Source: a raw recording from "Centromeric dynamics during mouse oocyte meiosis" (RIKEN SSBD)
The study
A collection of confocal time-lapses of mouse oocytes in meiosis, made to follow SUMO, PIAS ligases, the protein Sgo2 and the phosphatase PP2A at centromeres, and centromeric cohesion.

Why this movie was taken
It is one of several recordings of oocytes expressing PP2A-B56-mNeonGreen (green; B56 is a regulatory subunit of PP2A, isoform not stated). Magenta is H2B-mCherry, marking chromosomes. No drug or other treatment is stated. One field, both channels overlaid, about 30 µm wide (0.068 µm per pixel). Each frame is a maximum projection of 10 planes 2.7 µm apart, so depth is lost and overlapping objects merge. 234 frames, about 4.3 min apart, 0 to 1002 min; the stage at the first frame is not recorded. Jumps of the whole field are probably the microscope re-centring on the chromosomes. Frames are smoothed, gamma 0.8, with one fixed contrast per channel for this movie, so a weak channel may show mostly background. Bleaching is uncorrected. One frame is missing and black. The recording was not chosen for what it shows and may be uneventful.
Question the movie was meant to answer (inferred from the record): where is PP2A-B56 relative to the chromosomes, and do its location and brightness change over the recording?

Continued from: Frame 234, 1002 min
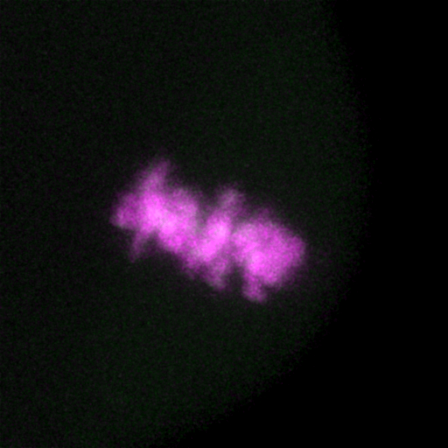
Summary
This oocyte completed meiosis I and stopped in meiosis II. In prophase arrest at 0 min, chromatin wrapped the presumed nucleolus. PP2A-B56 briefly filled that sphere at 17 min and the shell had collapsed by 22 min, probably around germinal vesicle breakdown; the chromosomes then condensed and spread. Rods and a forming band appeared by 168-189 min, and most bivalents joined a ragged plate by 318 min, their parallel orientation suggesting opposed kinetochore pulling. Homologues separated between 439 and 443 min, presumably after separase cleaved arm cohesin.

The retained set drew into a cap by 482 min and scattered by 538 min, as a new spindle presumably formed without visible decondensation. Congression and spindle tilt then produced an irregular meiosis II plate that kept rearranging to 1002 min without anaphase II, consistent with cytostatic arrest.

PP2A-B56 reached presumed centromeres as chromosomes individualised, where other work says it protects Rec8 and stabilises attachments. It built up on the bivalents until metaphase I, appeared much more strongly at the anaphase midzone as the chromosomal signal dipped, and then accumulated over whole meiosis II chromosomes to the end.

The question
The movie answers this largely. PP2A-B56 has no chromosomal foci at 0-86 min. A few appear at about 95-108 min, some two dozen by 116-129 min, and they sit on outward-facing chromosome tips at 189-318 min. The signal over the chromosomes, relative to H2B-mCherry, rose from about 0.07 at 172 min to 0.25 at 413 min. At 447 min the brightest signal is a midzone band, with foci left at poleward tips of both sets. The band narrowed and brightened by 464 min, and its remnant was still seen at 615 min. On the retained chromosomes the ratio fell to about 0.14 at 482-516 min, then climbed to 0.31 by 1002 min while the cytoplasm stayed nearly level.

Location and brightness therefore both change clearly, and the three other oocytes recorded the same way show the same late rise. It is not bleed-through, since bright early chromatin gave a ratio of 0.05 or less, and bleaching would work against it. Brightness at centromeres themselves is less certain: centromeres are unlabelled, and in meiosis II the signal follows the chromatin. Protection of cohesion was not tested.

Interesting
1. PP2A-B56 concentrates at the midzone far more than at centromeres. It may counter Aurora B phosphorylation and organise the central spindle or cytokinesis; KIF4A-PP2A-B56 acts there in mitotic cells (PMC7108865). The location is near certain, the role a guess. Test: co-image tubulin, KIF4A and endogenous B56, and express B56 mutants unable to bind midzone partners.

2. PP2A-B56 dips on chromosomes after anaphase I and then spreads over whole meiosis II chromosomes, roughly doubling relative to H2B-mCherry. A scaffold under Cdk1 control, such as RepoMan in mitotic cells (PMC4703885), could explain this, or growing excess of the reporter. I am confident of the rise and unsure of its cause; since pericentromeric cohesin is not robustly protected in metaphase II arrest (PMC12436617), it need not mean protection. Test: stain endogenous B56 through the arrest, deplete RepoMan or Sgo2, and inhibit Cdk1.

3. Meiosis II chromosomes kept moving for hours, and one left the plate by 817 min, stood clear at 890-894 min, returned to the plate edge by 924 min and joined it by 963 min. It carried PP2A-B56 throughout. Attachments or cohesion may be weak, or spindle tilt may exaggerate the movement. I am fairly sure of the excursion, unsure of its cause. Test: track labelled kinetochores and spindle poles, measure sister kinetochore distance and cold-stable attachments, and compare with unimaged controls.

